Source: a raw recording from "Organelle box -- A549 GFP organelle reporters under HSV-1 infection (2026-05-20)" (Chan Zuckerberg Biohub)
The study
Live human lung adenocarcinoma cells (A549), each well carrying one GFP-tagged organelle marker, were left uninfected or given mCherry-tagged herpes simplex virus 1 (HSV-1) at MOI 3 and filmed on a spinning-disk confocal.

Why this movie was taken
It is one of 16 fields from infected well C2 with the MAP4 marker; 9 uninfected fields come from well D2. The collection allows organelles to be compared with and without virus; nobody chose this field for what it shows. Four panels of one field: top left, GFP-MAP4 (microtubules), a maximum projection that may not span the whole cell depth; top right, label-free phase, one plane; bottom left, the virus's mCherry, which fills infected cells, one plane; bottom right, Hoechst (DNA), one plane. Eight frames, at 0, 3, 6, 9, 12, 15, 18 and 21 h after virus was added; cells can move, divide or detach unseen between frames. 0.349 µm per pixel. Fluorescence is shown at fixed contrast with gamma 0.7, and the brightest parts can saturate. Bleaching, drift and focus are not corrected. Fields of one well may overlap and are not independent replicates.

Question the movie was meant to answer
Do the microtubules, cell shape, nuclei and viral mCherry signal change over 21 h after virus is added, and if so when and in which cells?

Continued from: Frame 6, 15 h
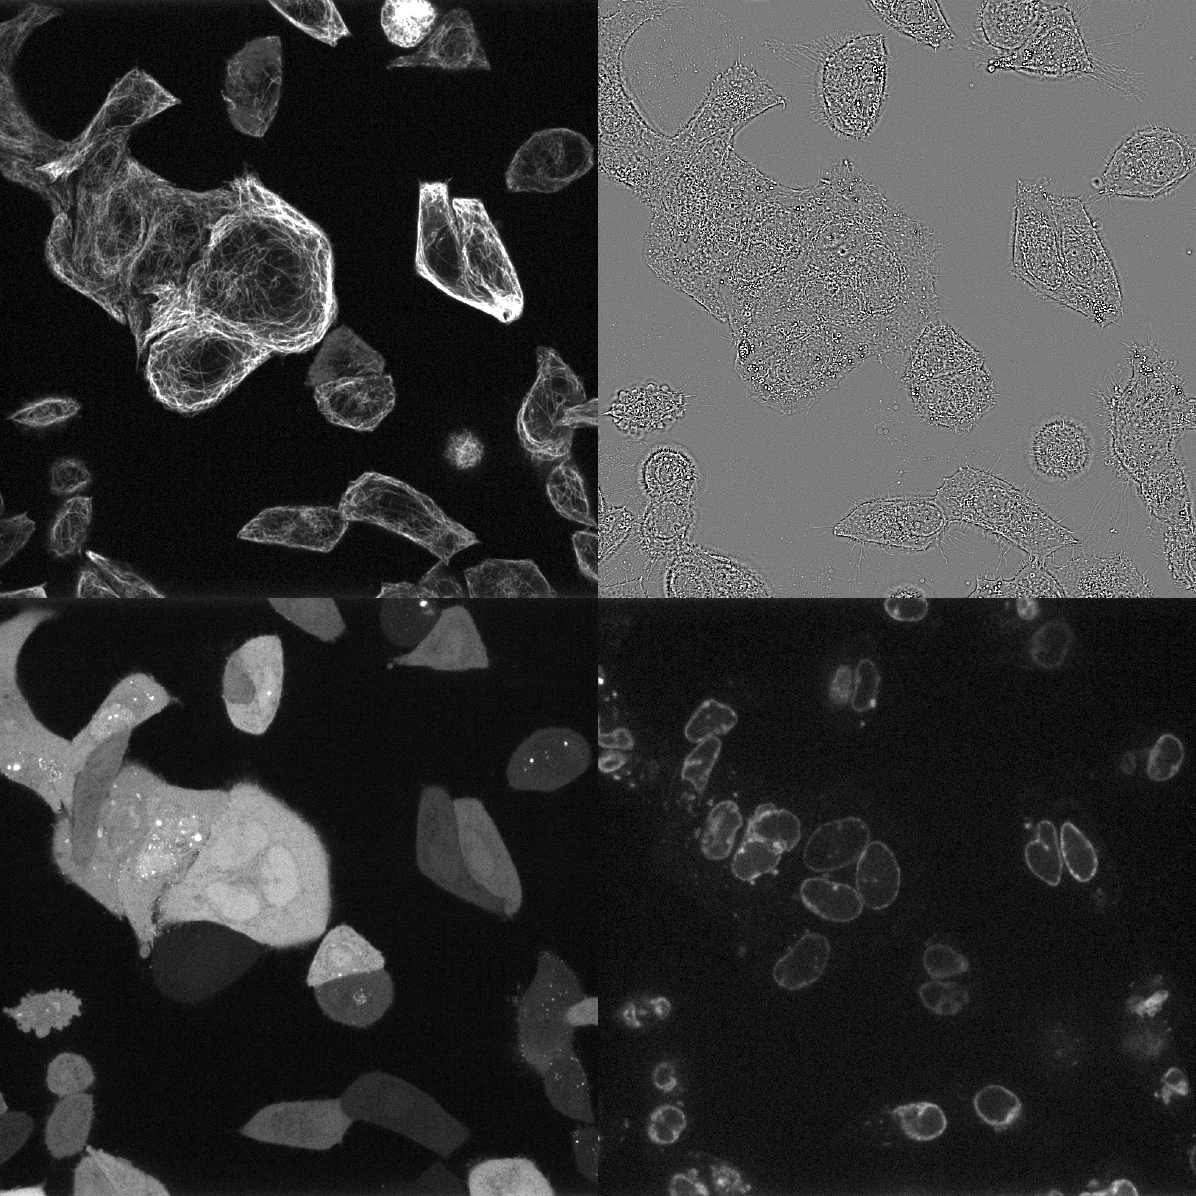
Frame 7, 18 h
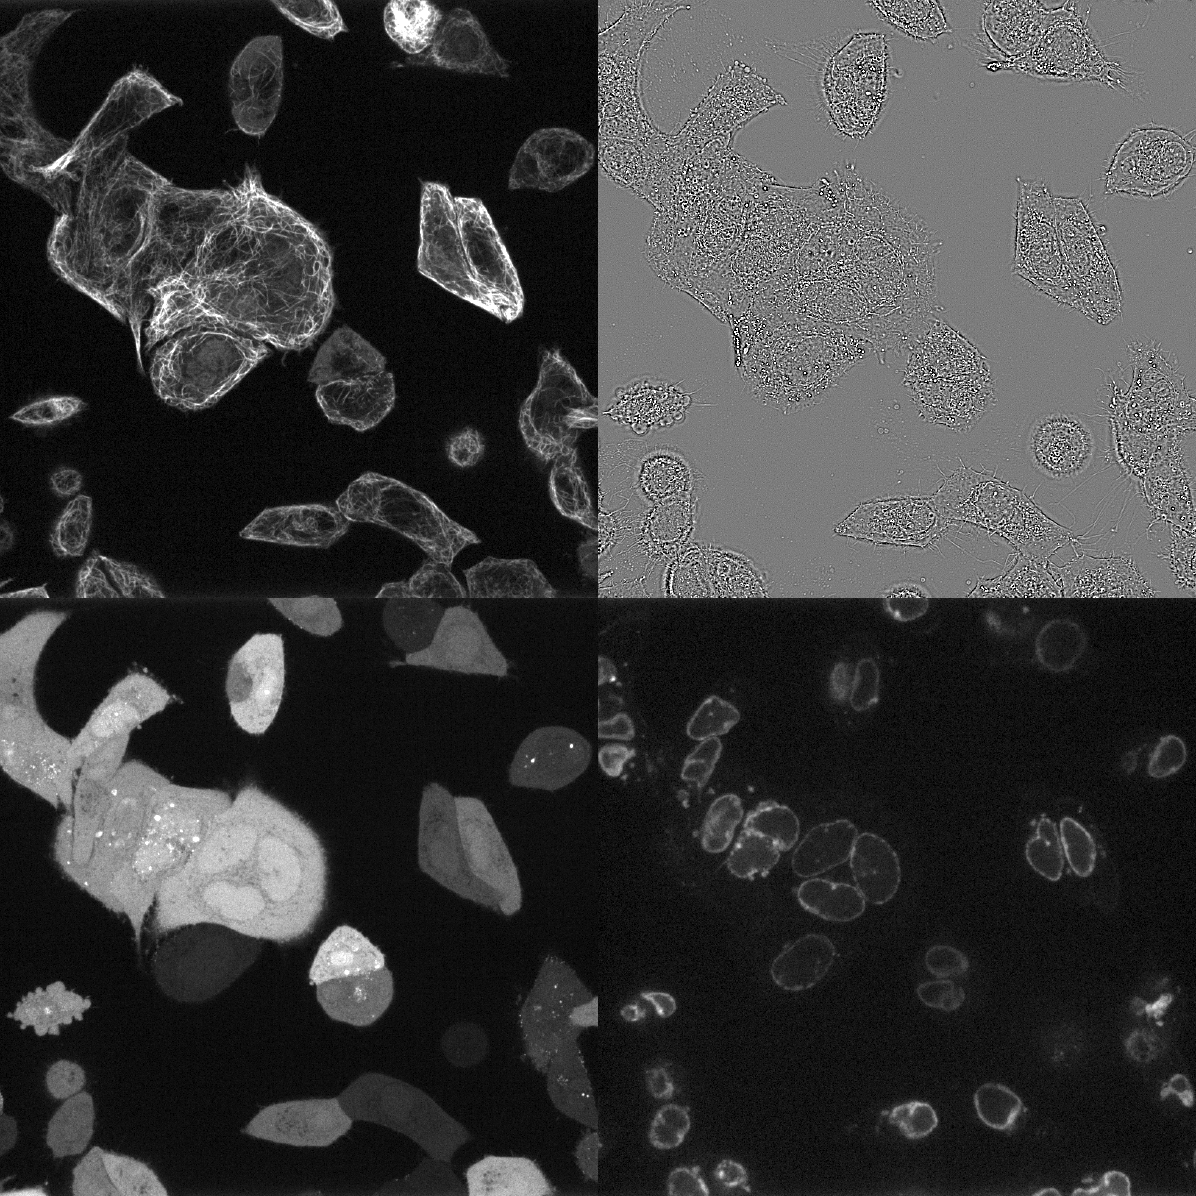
Microtubule organisation is now giving way inside cells whose outlines barely change. In the cell with three grouped nuclei, the dense MAP4 ring has loosened into shorter, wavy, curled filaments. The barely mCherry-positive cell below it has lost most strands over its nucleus, where diffuse MAP4 now shows, still encircled by filaments. The same haze appears over nuclei of the multinucleate cell, the left member of the right-hand pair and the upper-right cell. It matches the Hoechst outlines, so freed GFP-MAP4 or a fragment is probably entering nuclei across several cells. Loss of stabilising MAP4 binding or of microtubule anchoring could explain the rest; haze above or below nuclei is also possible in a projection.

Nuclear mCherry enrichment continues in the multinucleate cell, the elongated upper-left cell and the brighter member of the lower pair. The dim strip-like cell in the island now nearly matches its neighbours, through late expression or possibly fusion.

The rounded cell is finally faintly mCherry-positive, so it may already have been infected when its reporter was undetectable. The blebbed cell still retains mCherry.

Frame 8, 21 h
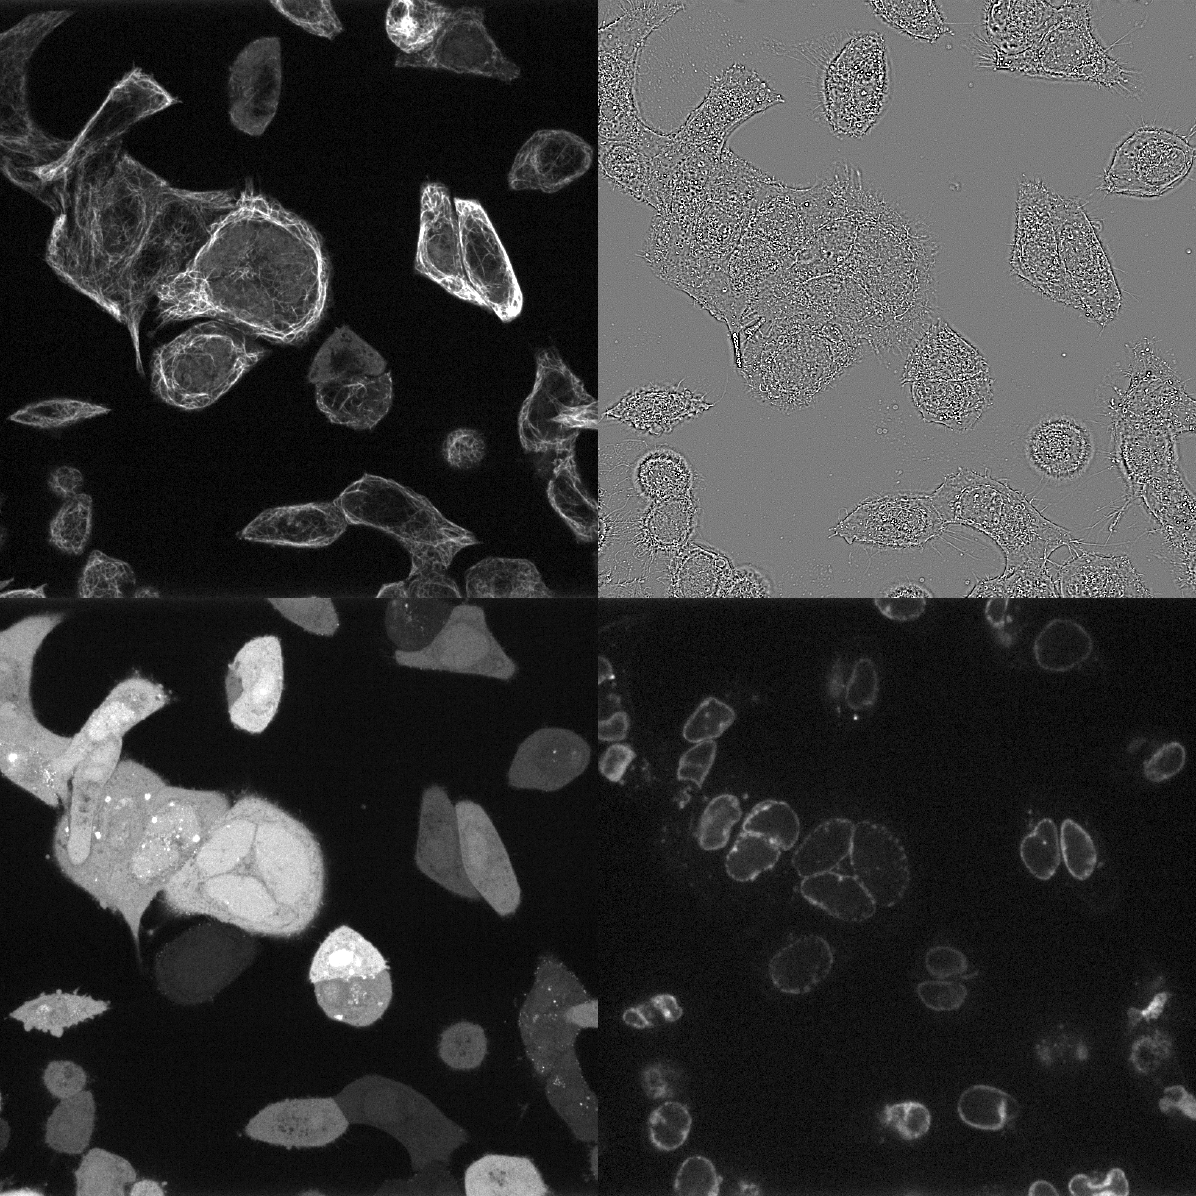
Nuclear swelling and loss of central microtubules now go together in the cell with three grouped nuclei. Its mCherry-rich nuclei have enlarged to roughly twice their 0 h area and press on one another, while their Hoechst rims have thinned into beads, consistent with replication compartments filling the nuclei and squeezing chromatin to the envelope; nuclear volume also grows in other HSV-1-infected cells (PMC5473834). MAP4 has returned to a dense peripheral ring, leaving haze and a few strands over the nuclei, so the loosening at 18 h was a rearrangement; swollen nuclei may push microtubules outward. The barely mCherry-positive cell below also has beaded Hoechst in a nucleus about twice its 0 h area, again separating nuclear change from reporter brightness. Diffuse MAP4 persists over its nucleus, over the left nucleus of the right-hand pair and in the upper-right cell.

The upper pair has lost most distinct filaments, probably through depolymerisation or MAP4 release. The rounded cell's mCherry has risen sharply, supporting delayed expression.

The blebbed cell has re-spread into a spindle with MAP4 filaments, so its blebbing did not end in death, although its Hoechst stays in bright-rimmed lobes. The strip-like cell now outshines its neighbours behind a sharp border, arguing against fusion with them.

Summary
HSV-1 must deliver its genome to the nucleus before viral genes are expressed; from other work, capsids travel there along microtubules. At 0 h, A549 cells form spread islands with interlaced MAP4 filaments, intact Hoechst-filled nuclei and no mCherry. By 3–6 h cells retract and separate, often before detectable mCherry, and the area MAP4 covers falls by nearly a third. Viral expression is evident in many cells by 6 h and rises unevenly through 21 h. From 6 h, and widely by 9–12 h, Hoechst shifts to nuclear rims, probably as replication compartments displace chromatin. From 9–15 h microtubules redistribute toward cell margins in several cells. At 9 h two mCherry-positive cells turn largely diffuse for MAP4; the lower-pair cell stays so, while the upper-pair cell regains a few strands before losing them by 21 h. From 18 h diffuse MAP4 also appears over nuclei in several cells. By 21 h the multinucleate cell has nuclei about twice their first area and a peripheral MAP4 ring. The right-hand pair keeps its outline and peripheral filaments. Infection therefore progresses cell by cell, and most cells remain attached.

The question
The movie answers this largely. All four features change. Cell shape changes first (3–6 h), across positive and negative cells; mCherry is barely visible at 3 h, clear at 6 h and spans nearly every cell by 12 h. Nuclear rims emerge at 6 h and are widespread by 9–12 h; the strongest swelling, at 21 h, is in the trinucleate cell and the faintly positive cell below it. MAP4 changes from 9 h, first in the brighter upper-pair cell and the positive lower-pair cell, then at 15–21 h in the trinucleate cell and its faint neighbour. In four uninfected fields cells instead spread to near confluence, without mCherry or the widespread rimmed nuclei seen here, and a second infected field retracts similarly. Retraction and rims therefore belong to the infected well, though one well of each kind cannot separate virus from inoculum handling. Uninfected MAP4 is often out of focus, so it is a weak control for filament loss, and MAP4 release cannot be separated from microtubule loss. Three-hour gaps and single-plane nuclei limit timing.

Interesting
1. One cell below the central island stays barely mCherry-positive, yet develops Hoechst rims, then beads, a nucleus about twice its first area, and a MAP4 ring. Viral replication may outpace reporter expression, or host stress may contribute. The mismatch is clear; its cause is not. Stain ICP8 and viral DNA after live imaging.

2. Three nuclei lie in MAP4 domains parted by a dark cleft at 0 and 3 h, but share one MAP4 and mCherry outline from 6 h. Neighbouring cells may have fused, although overlap, or one cell that was multinucleate from the start, remains possible, and equally bright neighbours can hide a border. My confidence in fusion is moderate at best. Film a membrane marker every few minutes, and compare a fusion-defective virus, complemented so it can enter, with uninfected cells.

3. mCherry becomes enriched in swollen nuclei, modestly (roughly 10–20% over cytoplasm in the trinucleate cell), from 6–9 h in two of its nuclei and in other cells by 12 h. Altered nuclear transport, retention or exclusion from organelle-crowded cytoplasm could explain it. Enrichment is well supported, its mechanism unknown. Use z-stacks, FRAP, free-GFP controls and viral DNA polymerase inhibition.

